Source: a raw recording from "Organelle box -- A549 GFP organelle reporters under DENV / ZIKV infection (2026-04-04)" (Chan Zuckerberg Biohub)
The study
Live A549 human lung adenocarcinoma cells, each well carrying one GFP-tagged organelle marker, were imaged in 3D every 6 h on a spinning-disk confocal under three conditions: uninfected, Dengue virus-infected or Zika virus-infected. The collection covers seven markers; for this one, each condition is one well with 8 or 9 fields. Fields of one well may overlap and are not independent replicates.

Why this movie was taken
It is one field of the Zika virus well (A3), not chosen for what it shows. Left panel: GFP-tagged LAMP1, a lysosome marker, as a maximum projection that may not span the cells' whole depth, shown with gamma 0.7; the brightest parts can saturate. Right panel: label-free phase of the same field, one plane. Scale 0.352 µm per pixel. There are only 5 frames, at 0, 6, 12, 18 and 24 h after the first; filming began a few hours after virus was added, and no dose is given. No channel reports which cells are infected. Cells can move, divide or detach unseen between frames. Contrast is fixed across this marker's movies, with no added correction for bleaching, drift or focus.

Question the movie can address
Do the amount, brightness or distribution of LAMP1 signal, or the cells' shape and number, change over 24 h in the Zika virus well, and does any change differ from that in the uninfected and Dengue virus wells?

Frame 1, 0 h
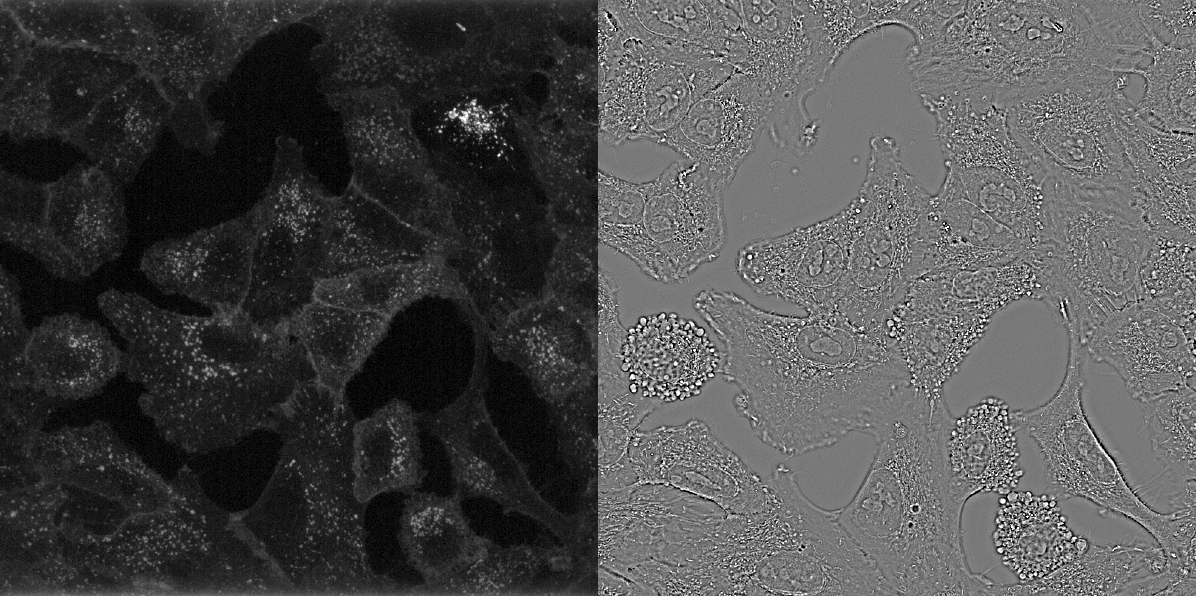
These A549 lung epithelial cells carry GFP-LAMP1, a heavily glycosylated protein of the late endosome and lysosome membrane. Lysosomes receive cargo from endocytosis and autophagy, digest it, and move along microtubules between the nucleus and the periphery. In other work, Zika virus enters through acidifying endosomes and then replicates on remodelled ER, and flaviviruses alter autophagy, so infection could change lysosome number, position or LAMP1 load. The film asks whether that happens over 24 h.

At this first time point, already a few hours after virus was added, most cells are flat, spread and joined in islands, leaving about 15% of the ground bare. Their LAMP1 sits in many separate puncta, clustered beside the nucleus in some cells and scattered in others, as expected of a working lysosome population. Fainter LAMP1 outlines cell borders, consistent with a plasma membrane pool; in other cells, much newly made LAMP1 passes through the surface on its way to lysosomes (PMC13193097). One cell has a far brighter, dense cluster, yet the rest of its body is dimmer than its neighbours. More reporter throughout would be expected to brighten its surface too, so unusually complete delivery to lysosomes, or autofluorescent contents, may explain it better.

Three compact cells are covered in round, refractile bodies in phase, yet keep LAMP1 puncta. They may be blebbing and stressed, or poorly spread. Uninfected cells in this experiment carry the same bodies, so these need no virus.

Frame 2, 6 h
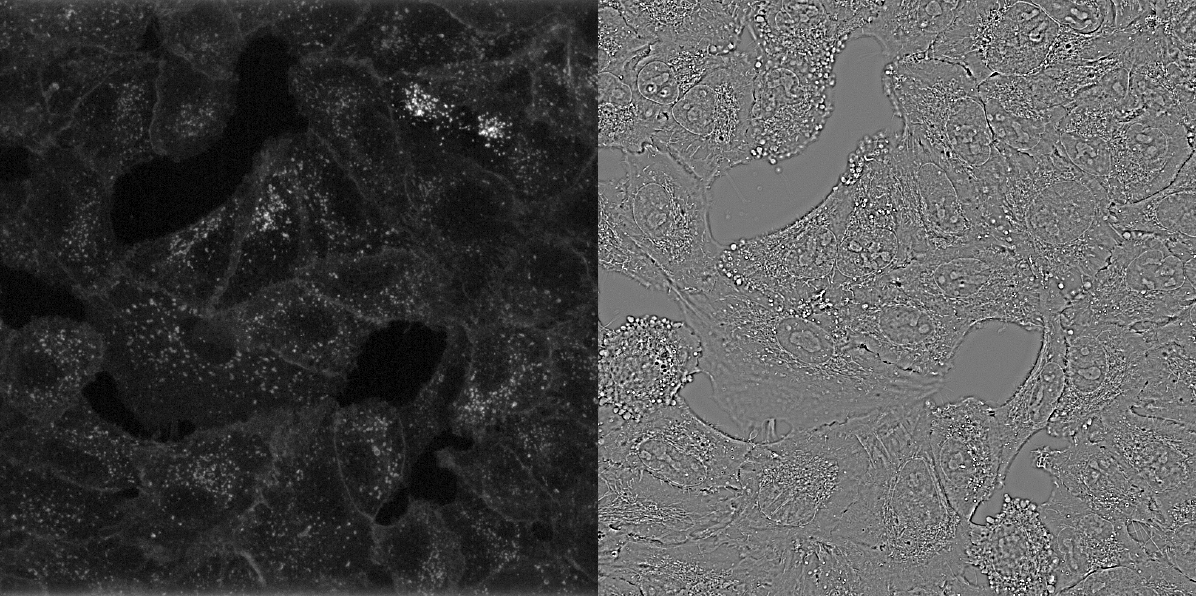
The island is closing its gaps as cells spread, crawl and perhaps increase in number. The upper and central openings have each shrunk to about half their area, and cells now meet across space that was bare at 0 h; uninfected fields close their gaps too. A population that is still adherent and expanding shows no sign of widespread virus-induced cell loss.

The single very bright LAMP1 cluster has become two, about 26 µm apart, which together hold slightly more signal than the one at 0 h. The cell probably divided and shared its lysosomes between two daughters, so whatever made its lysosomes bright was inherited with them. Division itself fell between frames, so a cluster splitting within one cell or a second bright cell moving in remains possible.

Elsewhere lysosomes remain separate puncta, with no consistent shift in brightness or position. Of the three cells covered in refractile bodies, one of the lower pair now looks flatter with fewer of them and two still carry many, while cells bordering the upper gap now show them along their margins. This favours a reversible surface or spreading state over committed death.

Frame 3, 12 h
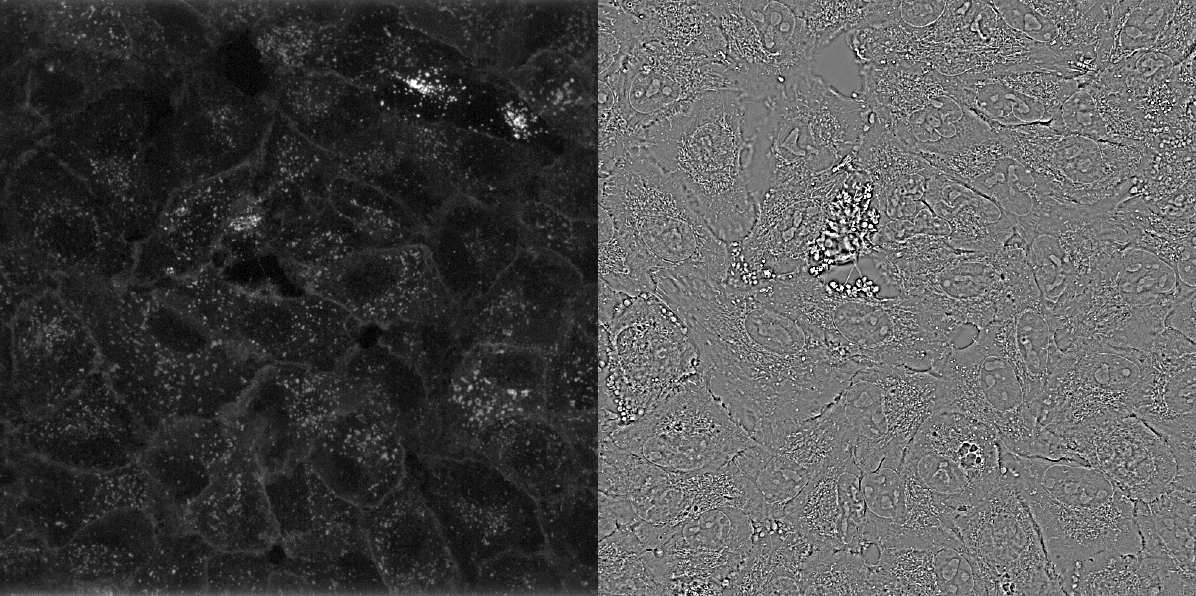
The monolayer is almost sealed: cells have crawled and spread into the upper and lower central openings, leaving about 1% of the ground bare. Growing crowding argues against widespread cell loss so far.

One cell is an exception. Near the former edge of the upper gap, where cells carried refractile bodies at 6 h, a contracted, strongly refractile, lobed mass now sits beside a newly opened gap. A dense LAMP1 cluster overlies it. A looser cluster already lay beside the nucleus of the cell here at 0 and 6 h, so its lysosomes were probably perinuclear before they drew together, perhaps as that cell contracted; a cell beneath could also hold them. This looks like apoptotic-type blebbing, which tempers my earlier preference for a reversible state.

The left-hand refractile cell, however, has flattened and keeps beads mainly at its margin. The lower cell that flattened by 6 h is probably the one now holding round vacuoles beside its nucleus, since it occupies the same place. They could be swollen endosomes from retrieved surface membrane, or engulfed debris. The third is no longer recognisable; it spread, moved or detached unseen.

The two bright LAMP1 clusters have moved to about 36 µm apart, favouring separate cells. Elsewhere lysosomes stay punctate, with no field-wide change attributable to infection.

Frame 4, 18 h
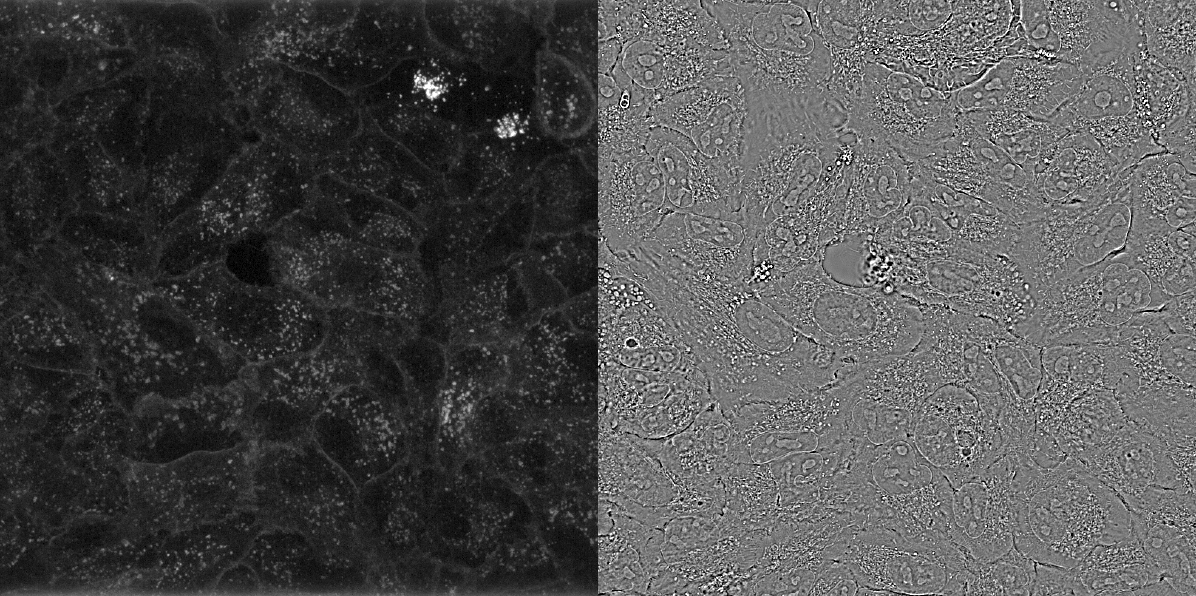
The epithelium is now nearly continuous: the upper opening is bridged by a thin, faintly ribbed sheet, probably a lamella from neighbouring cells, and the small lower gap has also closed. One rounded hole remains in the centre.

Beside that hole, the large refractile mass has shrunk to a small group of bodies, and the dense LAMP1 cluster that overlay it has gone. Cells around the hole instead carry separate, scattered puncta. The contracted cell may have died and shed most of its remains, been partly engulfed, or respread; the six-hour gap hides which. Whichever occurred, damage has not spread through the sheet.

The two very bright LAMP1 populations persist as separate clusters, and both have drawn their outlying lysosomes inward. Gathering near the nucleus, as dynein-driven transport can do, is probable. Their summed signal is also about a quarter higher than at 12 h, so these lysosomes are gaining LAMP1 or fluorescent contents as well as packing closer. Neighbours show no matching shift. The vacuolated lower cell retains a few dark vacuoles. Field-wide, LAMP1 remains punctate, without a clear Zika-attributable change.

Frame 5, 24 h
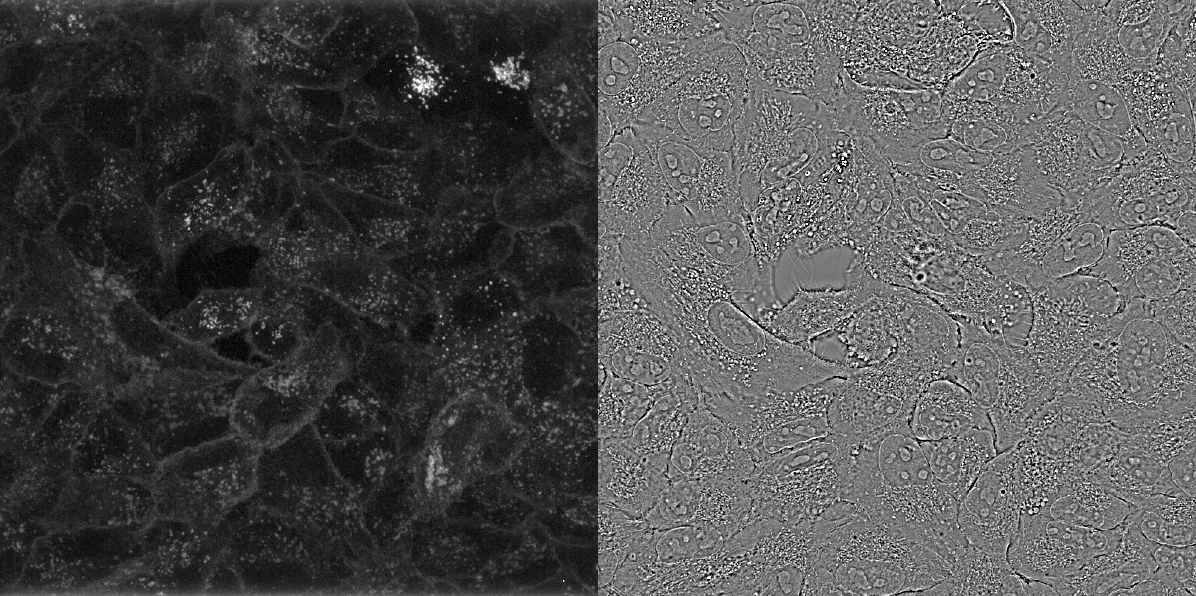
The epithelium stays largely continuous, but it has loosened in the centre: the hole there has widened, from about 110 to nearly 200 µm², and a smaller gap has opened below it. Between them sit two small neighbouring cells, each with its own LAMP1 puncta, where one broad cell lay at 18 h. That cell probably divided and its daughters have not fully respread, although local contraction would also open gaps. The upper space, bridged by a thin lamella at 18 h, now holds granular cell bodies.

The refractile bodies have left the hole's edge, and a smaller group lies over a neighbouring cell, stuck to it or perhaps engulfed. Both very bright lysosome populations have loosened, so the compaction at 18 h was transient rather than a progressive collapse. Their summed LAMP1 signal has kept rising, to nearly twice that of the single cluster at 0 h. Several lower cells show stronger LAMP1 outlines, perhaps because crowded cells stand taller.

Over 24 h, recognisable nuclei rise from roughly 30 to about 45, and the field shows neither widespread cell loss nor a uniform lysosome shift. Typical LAMP1 signal rose by about a fifth with little change in punctum density; two uninfected fields rose by about 15%. Absence of loss is weak evidence against infection: in A549 cells given another Zika strain, rounding began near 24 h and detachment was complete near 60 h (PMC9431523). Excluding a Zika effect still needs an infection marker.

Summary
Lysosomes digest material delivered by endocytosis and autophagy, and LAMP1 marks their membrane, with a smaller pool at the cell surface. Zika virus is known to enter through endosomes and replicate on ER, so infection could disturb this system. Here the A549 cells mainly built an epithelial sheet. At 0 h they formed islands with about 15% of the ground bare, by 6 h 6%, and from 12 h the layer was nearly continuous, while recognisable nuclei rose from roughly 30 to 45. At 24 h it loosened locally around a central hole, perhaps where a cell had divided. LAMP1 stayed in separate puncta throughout.

Individual cells departed from this pattern. Three carried refractile bodies at 0 h. One lobed, contracted mass appeared at 12 h, shrank by 18 h and left the hole's edge by 24 h, probably through death and clearance. One very bright lysosome cluster became two by 6 h, probably by division; both remained at 24 h, and their combined signal had nearly doubled since 0 h.

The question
This movie answers the question partly. Cells fill the gaps from 0 to 18 h and remain mostly attached at 24 h, so there is no widespread loss. Typical LAMP1 signal over the cells rose by about a fifth, mostly in the diffuse and surface component; punctum density stayed within about 12% of its 0 h value. Cell shape changed as crowding grew; the contracted mass at 12 h and vacuoles at 12–18 h were local.

Other fields of the experiment give a limited comparison. Two uninfected fields also closed their gaps, and their LAMP1 rose by about 15%. A second Zika field rose by 30%. Of two Dengue fields, one lost about a fifth of its LAMP1 signal and over a third of its punctum density, while the other barely changed. Nothing here sets Zika apart from uninfected cells. Each condition is one well, though, so the Dengue difference may be field or well variation. In A549 cells given another Zika strain, rounding began near 24 h after infection and detachment was complete near 60 h (PMC9431523), so this film may end too early. Without an infection marker, a Zika effect is neither shown nor excluded.

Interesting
1. The very bright lysosome populations lie in cells whose bodies have little surface or diffuse LAMP1 (0–24 h), whereas dimmer neighbours have outlines. Similar cells occur in an uninfected field and a Dengue field, so infection is not required. Simple high reporter expression fits poorly; stronger lysosomal retention or autofluorescent contents could explain it. I am fairly sure of the pattern, not the cause. Surface LAMP1 staining, total LAMP1 staining and spectral imaging would test it.

2. Cells covered in refractile bodies at 0 h do not share one visible fate: one flattens by 6 h and another by 12 h, while the third is lost from view. An uninfected cell keeps such bodies for at least 12 h. They may be reversible blebs or spreading-related membrane stores, and they are not a Zika signature. Confidence in their nature is low to moderate; imaging every few minutes with annexin V and a caspase reporter would separate these.

3. The lower cell that shed its refractile bodies by 6 h is probably the one that shows perinuclear vacuoles at 12 h, with fewer at 18 h. Surface membrane taken back as it spread could have swollen its endosomes. Engulfed debris is possible, as is dilated ER, since Zika causes ER-derived vacuoles in other cells (PMC6971992). Confidence in their origin is low; ER and endosome markers plus viral envelope staining would test it.

